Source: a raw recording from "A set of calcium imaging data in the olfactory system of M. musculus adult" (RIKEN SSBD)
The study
In vivo two-photon GCaMP imaging of adult mouse sensory neurons, their axon terminals in glomeruli, and mitral/tufted (M/T) cells. The collection compares activity during nasal airflow (natural breathing, artificial sniffing or continuous flow) and during odors at several dilutions.

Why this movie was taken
It is one odor trial of many, not chosen for what it shows. A living, tracheotomized mouse with GCaMP3 (brighter when calcium rises) in M/T cells, probably dendrites in glomeruli, receives valeraldehyde 1:100 (inferred from the label) for 12 s. Onset near 55 s is inferred, not recorded; artificial sniff cycles are probably 0.6 s. Both panels show the same 390 x 24 µm strip, 0.66 µm per pixel before 3x enlargement. Top: fluorescence. Bottom: blurred dF/F against the 48-53 s mean: black no change, red to yellow to white increases, blue to cyan decreases. The 284 frames, 0.098 s apart, each average 3 scans and cover 48.0-75.9 s of an 81 s recording. Motion and bleaching are uncorrected; detector offset is not subtracted.

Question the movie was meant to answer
Does M/T-cell calcium change around the odor period, and if so where, when and in which direction?

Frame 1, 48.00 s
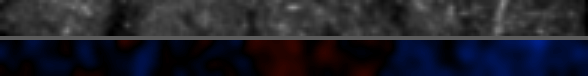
This strip probably crosses several glomeruli of the olfactory bulb, where mitral and tufted (M/T) cells spread their apical dendritic tufts. In each glomerulus, axons of sensory neurons expressing one odorant receptor release glutamate onto these tufts, while periglomerular and other local interneurons inhibit them and can carry inhibition between glomeruli. M/T cells also fire spontaneously, and airflow alone can drive their input rhythmically, so odor may push calcium up or down. The trial asks which happens when valeraldehyde joins the artificial sniffs.

For now the animal is in its pre-odor state. GCaMP3 shows moderate resting fluorescence in mottled neuropil patches parted by darker gaps, as expected of glomeruli packed with fine dendrites. Three are about 70-95 µm wide, close to the 78 µm median diameter of mouse glomeruli (PMC12686850); the one crossed by a bright, thin process, probably a dendrite passing through the plane, is at least 120 µm and may hold more than one glomerulus. Calcium is not uniform even at rest: a central stretch about 90 µm wide sits slightly above its own baseline mean, while the neighbouring territory containing the bright process sits slightly below. That patch-sized coherence suggests tufts within a glomerulus fluctuate together, though one frame cannot separate sniff-driven activity from spontaneous activity, noise or slight tissue movement.

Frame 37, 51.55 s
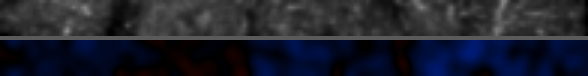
M/T tufts are already being driven by the artificial sniffs before any odor. In the territory with the bright process, calcium rises and falls about 6% to either side of its mean every 0.60 s, on both sides of the process and in the process itself. The outer tufts follow with about half that swing and the central ones with less, nearly in step; the territory beside the central one shows almost no rhythm. The present moment, with the bright-process tufts about 5% low, is one of these troughs, so it marks no lasting change.

Air movement without added odor is therefore enough to modulate several glomeruli. Olfactory sensory neurons are known to respond to pressure changes as well as to odorants, and this is held to be the main source of breathing-locked activity in the bulb (PMC8007577); traces of odor in the air are an alternative. The glomeruli differ in how strongly they follow the airflow, probably because their sensory axons differ in mechanical sensitivity.

The slight central rise at the start returns near 50.7 s and belongs to this weak fluctuation. A separate sniff phase for that patch is not supported. Any odor response must stand out from this rhythm.

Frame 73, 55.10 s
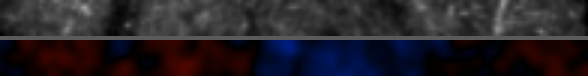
M/T tufts in two territories now rise at a moment when their sniff rhythm should be at its trough, close to the inferred odor onset. Through this interval the bright-process tufts kept pulsing with each sniff, but around a slowly sinking mean, from about 2% above baseline to about 5% below, so slow drift or waning airflow drive is already present here. One cycle ago they were about 8% low and the outer tufts about 6% low; now the outer tufts are about 4% above baseline and the bright-process tufts just above it. The central territory stays about 6% low, so this is not a uniform brightening.

Sensory input, perhaps the first valeraldehyde, may be starting to depolarize some tufts. The nominal 55 s onset cannot set the delay, because it was itself inferred from calcium signals, and a spontaneous surge or focus movement remain possible. Only persistence can decide. A steady airflow rhythm alone would not explain the switch.

The territory beside the central one has crept up to about 4% over the last 2 s, with brief peaks of up to 9% unrelated to the sniff rhythm, probably odor-independent activity.

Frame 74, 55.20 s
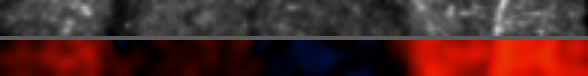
Calcium has surged in the M/T tufts of the territory with the bright process, turning the partial, faint rise of 0.1 s ago into a strong one across its whole width, from about 1% to 28% above baseline. The process itself and an oblique fibre at the territory's edge brighten too. The surge stops sharply beside the central territory, which stays slightly below baseline. The outer territory also climbs, but to only half as much, while the one beside the central territory stays unchanged and weakly raised.

Such selectivity fits odor input: sensory axons sharing a receptor release glutamate together, and calcium probably enters the tufts through NMDA receptors and voltage-gated channels. Within a glomerulus, glutamate spillover and electrical coupling are known to synchronize M/T cells, which could explain the patch-wide rise. Because the texture does not move, the focus shift I considered is now less likely. The surge sits on the rising part of the expected sniff cycle, as it should if an inhalation carried the odor in. GCaMP3's lag implies that neural activity began somewhat earlier; a spontaneous burst is not yet excluded.

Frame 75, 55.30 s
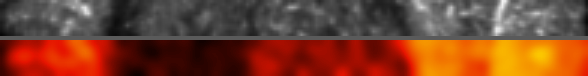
M/T tufts of the central glomerular territory have now joined the response, going from about 2% below baseline to a moderate calcium rise of about 19% within 0.1 s. The territory with the bright process climbs further and remains strongest, and the outer one roughly catches up with where that territory stood a frame ago. The territory beside the central one hardly takes part: it edges from about 4% to 6%, still within its pre-odor range.

The central rise is fairly even and ends abruptly at this nearly silent neighbour, rather than fading with distance from the strongest territory. It therefore looks more like the central glomerulus's own input than stray light or excitation spreading sideways. Its sensory neurons may bind valeraldehyde less strongly and so drive the tufts later, though local inhibition could also delay them. Three territories rising while one between them stays nearly flat makes a focus shift unlikely. The sharp limit I described beside the central territory was thus partly a difference in timing; whether the fourth territory is unresponsive or merely later is still open.

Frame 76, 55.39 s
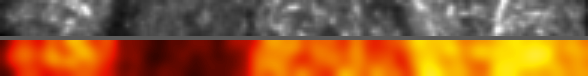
M/T tufts of the central glomerular territory make the fastest climb of this interval, going from about 19% to 51% above baseline in 0.1 s and overtaking most of the outer territory, which started earlier. Fine dendritic profiles brighten across the whole glomerulus, and the rise is if anything slightly greater on the side away from the bright-process territory. This further supports the central glomerulus having its own input rather than receiving spread from the strongest one. The bright-process territory still leads at about 71% but is climbing less steeply; the outer one gains about 15%, mainly in its middle.

A late start followed by such a steep rise makes my suggestion of weaker valeraldehyde binding less convincing. Brief inhibition, later recruitment of its sensory axons, or GCaMP3's nonlinear response to calcium could each probably produce it.

The fourth territory has doubled its small rise to about 12%, just beyond its pre-odor fluctuations. It rises across its whole width and a little more at the central border, so a weak, slow response of its own is likelier than out-of-focus light alone.

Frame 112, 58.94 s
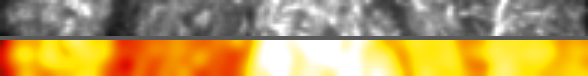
Odor-driven activity in the M/T tufts has become sustained and strongly paced by the sniffs. In the outer, central and bright-process territories calcium peaks every 0.60 s and falls back by roughly a third of baseline between peaks, several times the pre-odor swing, without returning to rest. Each inhalation probably renews glutamate release, and GCaMP3 is fast enough to follow it. A response that persists for over 3 s and repeats with every sniff makes a brief spontaneous burst unlikely.

The build-up takes two or three sniffs: a first peak at 55.49 s, then larger ones. The central territory overtakes the one with the bright process on the second sniff and stays strongest, while the bright-process and outer tufts peak at 56.58 s and then ease slightly. Starting first therefore did not predict the largest response, perhaps because input, local inhibition and adaptation differ between glomeruli.

The fourth territory is late and weaker: it rises over about 1.5 s to 81% at 56.87 s, then loses a third. Its own fine profiles brighten, so stray light alone cannot explain this. It follows the sniffs only weakly, and tends to be low when the others are high, so slower recruitment of its axons or inhibition tied to the others' activity could shape it.

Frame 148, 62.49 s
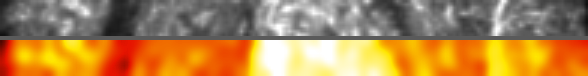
M/T tufts are still responding to what is probably ongoing valeraldehyde, but calcium is now sagging at different rates in different glomeruli. Averaged over whole sniffs, the rise in the outer and bright-process territories shrinks by about a sixth during these 3.5 s, and in the central one by less than a tenth, fairly evenly across its width. The central territory remains far the strongest. The fourth territory fluctuates irregularly but ends about where it began. The sniff-paced swings in the three strong responders hardly weaken, so each inhalation still delivers an effective input and the sag lies mainly in the level on which these pulses ride.

Bleaching or a falling odor supply should lower all territories more alike, so glomerulus-specific adaptation fits better. Desensitizing sensory neurons, less glutamate release per sniff or growing local inhibition could each contribute; the movie cannot separate them.

The bright process loses proportionally less than the tuft around it, so the decline is uneven within a glomerulus too, perhaps because individual M/T cells adapt differently.

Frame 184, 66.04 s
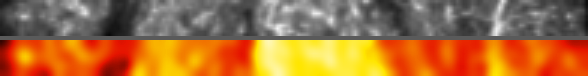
M/T tufts in three of the four glomeruli keep losing calcium, although valeraldehyde is probably still on. Averaged over whole sniffs, the rise falls in the central territory from about 120% to 89%, in the outer one from about 57% to 45% and in the bright-process one from about 61% to 51%. All three still pulse every 0.60 s. The bright-process tufts show one irregular cycle near 64.1-64.8 s, and the following sniffs return to the same slow decline, so this is no lasting drop. The process itself again holds up better than its tuft.

The fourth territory does not decline. It stays near 55%, now exceeding the outer territory and matching the bright-process one, so "late and sustained" describes it well. Its persistence argues against uniform bleaching and supports glomerulus-specific adaptation; weakly driven sensory axons may desensitize less, or inhibition may grow more elsewhere.

Its weak pulses come about half a cycle away from those of the bright-process tufts, as at 64.9 s, when it peaked as they reached a trough. Its sensory input may arrive later in the sniff, or inhibition driven by the other glomeruli may hold it down at their peaks; the movie cannot decide.

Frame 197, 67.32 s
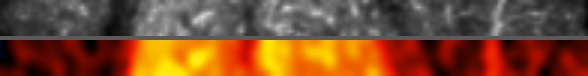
M/T tufts lose a sniff's worth of drive in three glomeruli, probably because valeraldehyde has stopped near 67 s. Up to here the odor-driven rhythm continued as before: calcium dipped by 66.53 s and peaked again by 66.73-66.83 s. Another peak was due near 67.4 s, but calcium instead keeps falling. By 67.32 s the outer and bright-process tufts have dropped to about 10-15% above baseline, from about 55-60% half a second ago. The central one stops falling near 61% and keeps much of its rise. Without fresh glutamate, spiking and calcium entry would decline, and the speed of the fall shows that GCaMP3 clears its signal here within a second.

The territory beside the central one climbs as the others collapse, from about 51% to 62%, and now rivals the central one. Its weak pulses had run against those of its neighbours during the odor, so inhibition tied to their activity could be lifting; its own later input or odor-off excitation is also possible.

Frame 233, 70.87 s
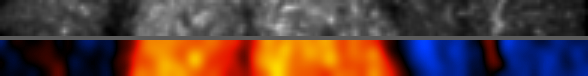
M/T tufts have split into two post-odor states, assuming valeraldehyde stopped near 67 s, and the sniff rhythm has returned in both. The bright-process tufts fall below their pre-odor mean by about 67.6 s, reach about 18% below near 68.4 s and show no sniff peak for almost 2 s. From 68.7 s they pulse again at about their pre-odor strength and recover to about 4% below on average, peaks touching the mean. Inhibition outlasting the odor or adapted sensory input could cause such a passing dip; bleaching would not recover. The process recovers further, to above baseline, and the outer tufts settle around theirs.

The central glomerulus rebounds to 82% at 67.82 s and 86% at 68.31 s, its neighbour peaks at 84% at 68.31 s, and both decline slowly. Their signal lasts over 3 s, whereas it cleared from the outer tufts within a second, so firing continues, perhaps from lingering odor, prolonged axonal input or recurrent excitation.

The central tufts, nearly in step with the bright-process ones during odor, now pulse about half a cycle apart from them. Odor thus set their timing, and a different drive, perhaps airflow-linked input shaped by inhibition, sets it now.

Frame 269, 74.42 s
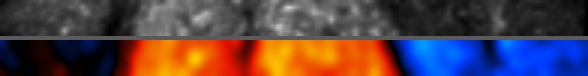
The M/T tufts keep their divided post-odor state about 7 s after the presumed odor stop, and in the bright-process territory calcium sinks again. Its recovery did not last: the mean over each sniff falls from about 6% below the pre-odor level at 71 s to over 20% below now, on both sides of the process, while its sniff-paced pulses fade. The process loses its slight rise and ends below baseline too, though by less than its tuft. Growing inhibition or weakened airflow-driven input could do this. Slow local drift is a serious alternative: this territory was already sinking before odor, and in three other trials of the same strip it stays near baseline at this time. The outer tufts change little, so bleaching or defocus across the whole strip is unlikely.

The central glomerulus declines only slightly and keeps pulsing with every sniff at undiminished strength. Its neighbour also eases; its pulses are less regular but now mostly coincide with the central ones. Sniff-linked input therefore still reaches both. Lingering valeraldehyde alone fits less well, because the glomerulus that responded first is no longer excited, unless its input has adapted. Prolonged axonal input or recurrent excitation could sustain the other two.

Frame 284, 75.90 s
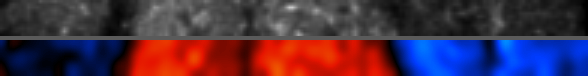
Two post-odor states persist to the end of the movie, and the M/T tufts of the two excited glomeruli are still driven rhythmically. Calcium in the central glomerulus peaks at 74.32, 74.91 and 75.51 s with dips between, the same 0.60 s spacing as throughout the trial. The final dimming is therefore another trough, not the end of the response. Its neighbour shares the first and last peaks but barely rises at 74.91 s, suggesting partly separate input.

This pacing favours sniff-driven glutamate release, on top of lasting depolarization, over self-sustained recurrent excitation or slow GCaMP3 decay alone. The tissue does not shift measurably with these pulses and the neighbouring territories do not pulse with them, so movement is an unlikely cause.

The bright-process territory stays low, about 22-25% below its pre-odor mean, with its sniff pulses reduced to about a quarter of their pre-odor size; its process is also below baseline, though less so. The outer one lies at or just below baseline. Stronger inhibition or weakened input could silence this rhythm. Recovery is not seen, and slow drift remains possible.

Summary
In each olfactory-bulb glomerulus, sensory axons sharing one receptor excite the M/T-cell tufts, while local interneurons restrain them. GCaMP3 reports the resulting calcium. Before odor, airflow alone already paced the tufts every 0.60 s, most strongly in the bright-process territory. At 55.1-55.2 s that territory surged and the outer one rose less; the central one followed at 55.3 s, and its neighbour climbed over about 1.5 s. During odor the first three pulsed with every sniff, nearly in step and several times more strongly than before (two to three times in the bright-process tufts), the central one on the highest plateau.

These three then declined at different rates, while the neighbour held steady. The last odor-driven peak came near 66.8 s. The outer tufts fell to baseline within a second; the bright-process tufts dipped below it, recovered almost fully by 70 s, then sank again from about 72 s. The central territory and its neighbour stayed excited to 75.90 s, the central one still pulsing with each sniff, now about half a cycle apart from the bright-process tufts. Differences in sensory drive, adaptation and inhibition could produce these separate courses.

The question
Yes: M/T calcium changes around the presumed odor period. It rises in all four territories, within about 0.3 s of each other in three and more slowly in the fourth (55.20 and 58.94 s). Around 67 s the directions diverge: two territories stay raised, one returns to about baseline and one falls below it (67.32 and 75.90 s).

Three other trials of the same strip and label show the same order of onset, the same sniff pacing and the same two territories left excited; in one of them both start and end come about one sniff later. This makes a spontaneous burst very unlikely. Attribution to valeraldehyde rather than to valve switching remains partial, because odor timing is inferred from the signals and no blank trial was examined. The late, deep fall of the bright-process tufts did not recur in those trials, so it is much less certain than the rise.

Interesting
1. Odor changes the timing as well as the size of activity. The central glomerulus pulses nearly in step with the bright-process one during odor and about half a cycle apart afterwards; in the other three trials it is out of step before odor too, and odor pulls it into step. Airflow and odor may reach its tufts at different phases, perhaps through inhibition. The shift is clear; the cause is a guess. Record airflow, image the sensory axons of the same glomeruli, and block GABA receptors locally.

2. Two glomeruli stay excited for at least 9 s after the others let go, in every trial examined. In the later-numbered trials the central one also starts about 25% or more brighter and its odor response is smaller, so the state may outlast a trial, though slight refocusing could contribute. Longer recordings with odor concentration monitored, and a switch to continuous flow after odor, would separate lingering odor from lasting excitation.

3. The bright process loses less than its surrounding tuft during the decline and the late fall. It may belong to a cell with different adaptation or inhibition, but blur and a sideways drift of about 1 µm limit confidence. Sparse labelling with simultaneous imaging of soma and tuft could test this.

